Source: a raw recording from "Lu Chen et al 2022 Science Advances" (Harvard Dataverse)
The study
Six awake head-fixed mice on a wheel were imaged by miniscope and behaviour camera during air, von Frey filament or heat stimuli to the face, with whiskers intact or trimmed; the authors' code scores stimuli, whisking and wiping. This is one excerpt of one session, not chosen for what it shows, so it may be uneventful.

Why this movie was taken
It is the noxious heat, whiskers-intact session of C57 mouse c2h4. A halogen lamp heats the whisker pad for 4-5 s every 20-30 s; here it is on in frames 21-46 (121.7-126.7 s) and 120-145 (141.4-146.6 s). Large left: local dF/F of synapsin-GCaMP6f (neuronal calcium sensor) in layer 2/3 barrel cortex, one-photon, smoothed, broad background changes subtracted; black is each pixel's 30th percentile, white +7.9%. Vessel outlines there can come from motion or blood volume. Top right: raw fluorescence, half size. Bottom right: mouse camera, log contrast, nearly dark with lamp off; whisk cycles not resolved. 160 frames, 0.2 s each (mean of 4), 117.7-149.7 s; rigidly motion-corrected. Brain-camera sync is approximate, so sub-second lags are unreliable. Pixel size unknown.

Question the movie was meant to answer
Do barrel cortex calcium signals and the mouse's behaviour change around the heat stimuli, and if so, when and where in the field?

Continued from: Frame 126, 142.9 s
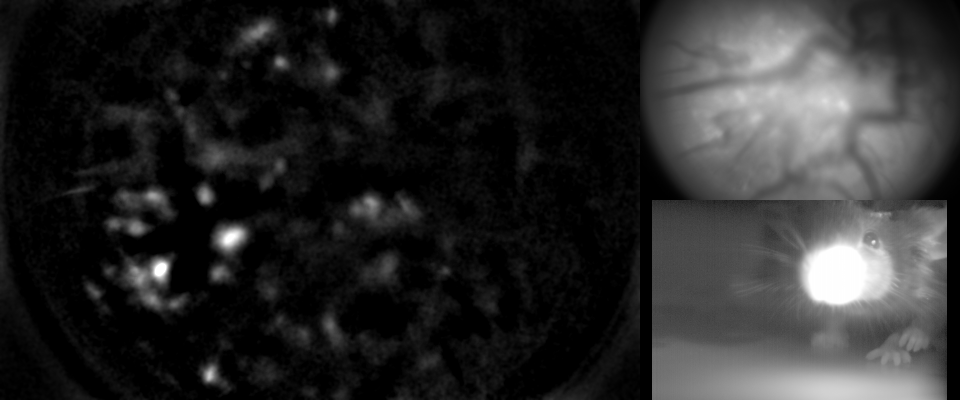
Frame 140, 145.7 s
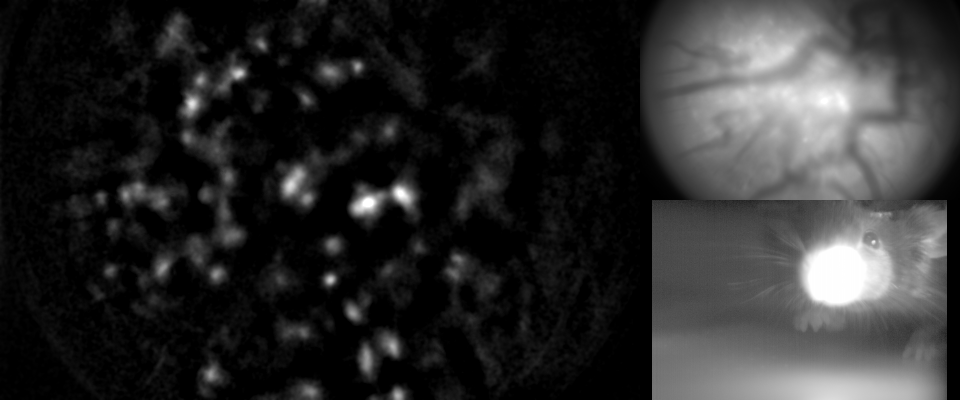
The barrel cortex now hands activity from the pre-lamp ensemble to a broader, still patchy set of neurons as heating and stepping overlap. The group right of centre grows further, is brightest at about 143.7-144.7 s, then partly dims as its right-hand member strengthens. A central group emerges by 143.9 s and resolves into compact members, while an upper-left row and several spots below and right of centre join by 144.7-145.7 s. Meanwhile the left cluster and the patch left of centre fade over about 3 s, so firing there probably tapers.

This recruitment is wider than in the first heating, and beneath it raw fluorescence rises across the whole field by about a tenth between 142.3 and 145.3 s. Background subtraction removes that broad rise, so the patchy signal cannot exclude general activation of the neuropil. Sustained nociceptor drive is plausible, but the forepaws repeatedly lift, land and change position and the whiskers shift, so locomotor arousal and whisker reafference could produce it too. One paw hangs just below the snout at 145.7 s without clearly touching the face; lamp glare prevents certainty, but this still looks like stepping.

Lower-right vessels darken around 143.9 s and partly recover, compatible with a blood-volume change or motion; the compact, lasting spots are better evidence of firing.

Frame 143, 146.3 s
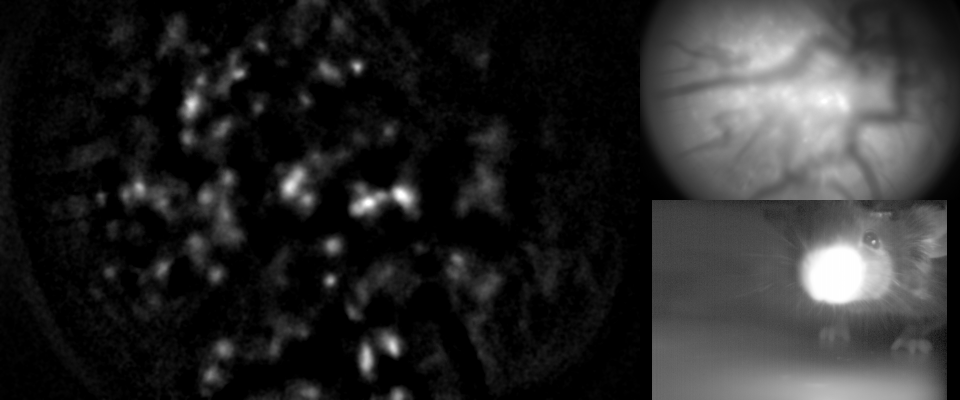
Late in the second heating, the mouse completes a step while the cortex largely holds its current ensemble. The paw that hung below the snout reaches forward with toes spread at 145.9 s, as the other forepaw lifts. By 146.1 s the first paw is farther back and the second is down, and both stay nearly in place through 146.3 s. This swing and placement confirm stepping rather than a wipe, perhaps with a brief pause beginning.

In the cortex, the central group and the right-hand member of the pair beside it stay bright, while that pair's left member dims. Near the lower margin, one small spot rises as another, higher up, fades. Such slow turnover fits continued firing plus lingering GCaMP6f calcium, and no surge follows the step.

The lower-right vessel darkens progressively, probably from rising blood volume after seconds of locomotion and activity, although brain motion could contribute. The lamp glow begins to weaken, so the fainter whiskers need not mean they moved.

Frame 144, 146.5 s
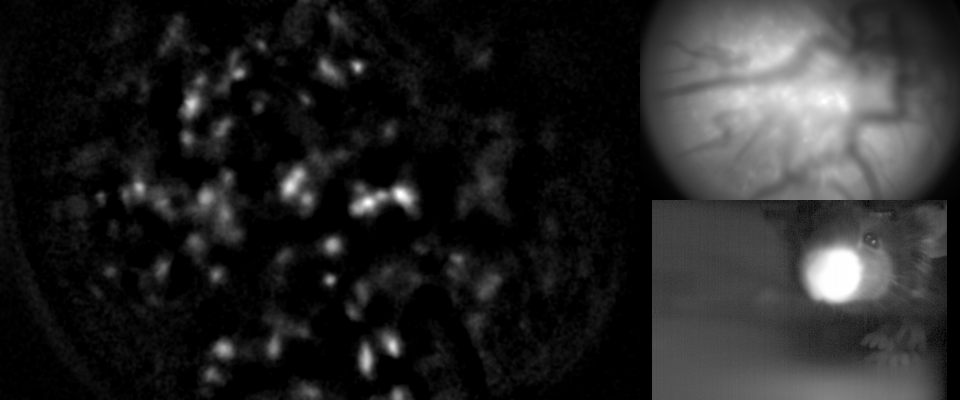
The mouse resumes stepping as the second heating ends, while the cortex keeps most of its late-heat ensemble. The forepaw that was planted under the snout is now drawn back beneath the chest, where the two paws' spread toes crowd together. They look partly doubled, as expected if they moved within the averaged 0.2 s. The possible pause suggested in the last note was therefore at most momentary. The paws have moved away from the face, so this is stepping, not wiping.

The central group and the pair to its right remain bright. Two small spots near the lower margin strengthen, while the diffuse patch far to the right and a spot toward the lower left dim slightly. These small rises suggest some continued firing, but 0.2 s is too short to separate stepping-related input from ongoing turnover. Persistence says little about a heat after-effect: GCaMP6f decays slowly, and the skin is probably still warm although the lamp is fading. The lower-right vessel stays dark, compatible with raised blood volume.

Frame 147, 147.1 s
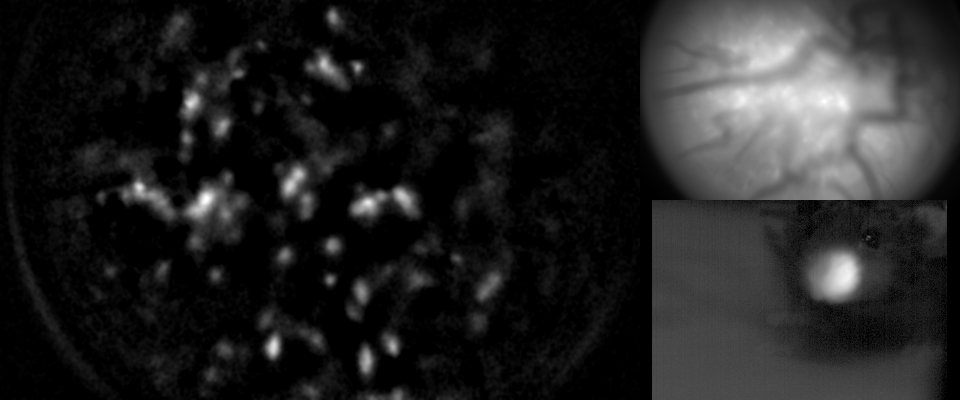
As the lamp fades, barrel cortex neurons re-form part of their ensemble instead of simply decaying. The cluster left of centre, just below the long vessel, has been rising since about 146.3 s and is strong by 147.1 s, and the chain of cells beside it, toward the left edge, brightens with it. The cluster lies at the site of the compact spot that fired before the second lamp, so the same neurons may be active again, now during stepping. An upper-centre group and one spot near the lower margin also strengthen, while that spot's left neighbour and the pair right of centre dim. These opposite changes favour new firing in selected cells over a global brightness shift. A similar redistribution accompanied the end of the first heating, but warm skin, stepping and ongoing activity remain possible drivers.

The mouse keeps stepping: a low paw changes position and outline through 146.9 s, then is lost in the dimness. No wipe is visible.

The lower-right vessel regains much of its brightness relative to nearby tissue over about a second, while the long vessel barely changes and the field's left rim brightens. Such uneven changes fit a slight tilt or shift of the brain at least as well as blood volume, and may colour some of the cortical changes.

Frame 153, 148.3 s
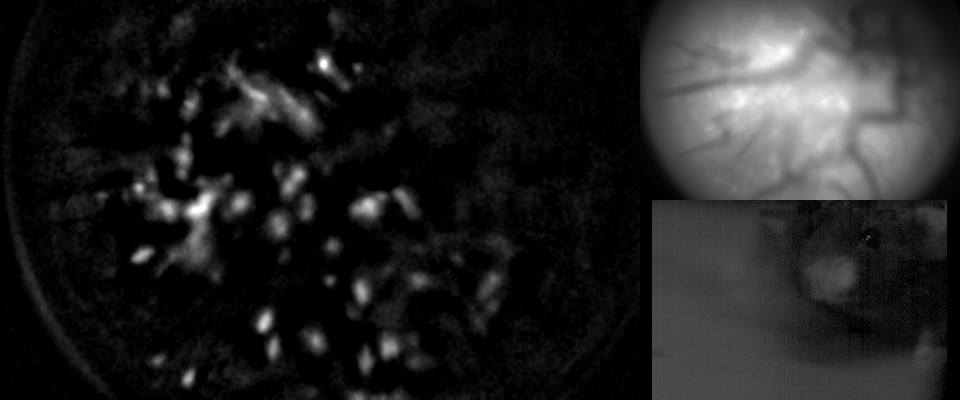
About one to two seconds after the lamp begins to fade, the barrel cortex recruits another set of cells, and a broader signal builds beside them. Above the long vessel, a streaked patch emerges by 147.5 s and strengthens steadily to 148.3 s, with raw fluorescence brightening there too. Its smooth, fibrous shape suggests neuropil or out-of-focus dendrites more than individual somata, although vessel or motion effects could contribute so near the vessel.

The cluster left of centre stays bright, while compact spots below and right of it, at the lower left and toward the lower margin also rise. The chain toward the left edge partly dims, as does the pair right of centre. These opposite changes support new firing over GCaMP6f decay. The first heating had a similarly timed upper-centre rise, but two trials cannot separate a heat after-effect from movement or ongoing activity.

A low paw reappears by 148.1 s, and the wheel surface and the limbs behind the head keep moving, fitting continued stepping. No wipe is visible.

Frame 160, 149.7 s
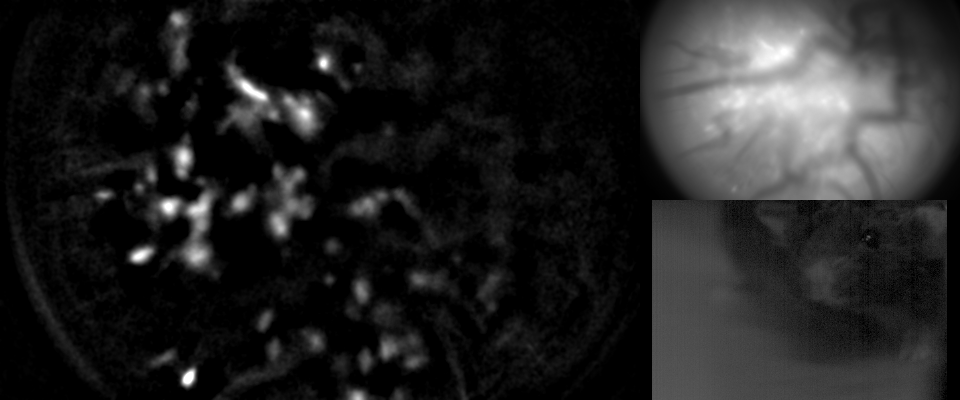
Two to three seconds after the lamp began to fade, the barrel cortex reaches its widest local activity of the excerpt and redistributes activity within a partly old ensemble. Above the long vessel, the streaked patch sharpens by 149.1 s into a thin, bright line and a rounder spot. The line could be a process or a vessel edge, the spot probably firing cells. Groups just below the long vessel and at the lower left brighten, and a lower-margin spot that was active around 133 s becomes strong again, while the centre of the cluster left of centre, the pair right of centre and another lower-margin group dim. Vessel outlines reappear at lower right from 148.7 s, so motion or blood volume contributes.

A paw appears low at 148.5, 149.1 and 149.7 s and a blurred one below and ahead of the snout at 148.7 s, fitting stepping, not wiping.

Overall, both heatings were followed by patchy recruitment within about a second and by stepping, after about 3 s in the first and 1 s in the second. A weak rise preceded the first lamp and a strong one the second, and activity stayed high through stepping with the lamp off, so a heat-specific response remains unproven.

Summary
Whisker and facial input reaches layer 2/3 barrel cortex through brainstem and thalamus. Local inhibition and behavioural state help keep firing there sparse, and GCaMP6f reports the resulting calcium with a lag and slow decay. Small groups of neurons were active throughout, handing activity to one another over seconds. A weak rise followed a brief movement (about 119 s) and preceded the first lamp onset (121.7 s). During heating, scattered groups strengthened by 122.3-122.7 s while whiskers and paws looked still, stepping began by about 125.1 s, and activity was redistributed after the lamp faded, including an upper-centre rise at 127.8-128.8 s. Activity stayed high until the mouse stopped at about 136.8 s, then dimmed. A strong leftward rise began at 139.6 s, before the second lamp (141.4 s). From about 142.1 s new groups appeared, stepping followed at once, and recruitment became broader by 144-146 s. After this heating, a patch above the long vessel built up from 147.5 s. Beneath these patches, raw fluorescence of the whole field rose during stepping and fell when the mouse stood. No face wipe was identified.

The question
Partly. Both signals changed around the heat. Compact groups rose about 0.4-1 s into the first heating and 0.5-1.3 s into the second, near the left edge and right of centre, and spread more widely in the second (143.9-145.7 s). The mouse stepped from about 125.1 and 142.5 s, and shifted its whiskers from 123.3 and 142.3 s. The local signal stayed patchy, but broad changes are removed from it; raw fluorescence rose by about a tenth across the field late in the first heating and during the second, and stayed high for about 10 s of stepping after the first lamp went off. That follows movement better than heat. The first heating gives the best hint of a heat response, since the early rise came without visible movement and far exceeded the weak rise before it. The second does not: a comparable rise preceded it (139.6-141.2 s) and movement began with the recruitment. In the same mouse after whisker trimming, a patchy rise also followed the first heating, but bursts as large came between heatings. In other work layer 2/3 of the barrel field responded little to noxious heat [PMC9243138]. Two trials and loose sync leave the cause open.

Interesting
First, the grouped rise before the second lamp came while paws, wheel, snout and whiskers showed no detectable movement and raw fluorescence across the field was falling. It could be a quiet-state fluctuation, very fine whisking or anticipation. I am confident of the rise, not of its meaning. Randomised and omitted heatings with fast whisker video would separate these.

Second, some sites are reused: a lower-margin spot is bright at 117.7, 126.6, 133.6 and 149.7 s and silent while the mouse stands before the second lamp, and a left-edge site is bright at 124.9-126.6 and again by 149.7 s. Recurring ensembles, perhaps tied to movement, could explain this. Confidence is moderate, because one-photon spots may mix cells. Two-photon tracking across many trials, compared with shuffled activity, would test it.

Third, the long vessel darkened against its surroundings around stepping (by 127.0 and 144.1 s) and recovered within about two seconds of standing still (138.0-139.2 s), which could reflect locomotion-linked blood volume. Confidence is low, because small brain shifts, focus changes and brightening of the neighbouring tissue coincide. Measuring vessel diameter and haemoglobin reflectance alongside a calcium-independent fluorophore would separate them.

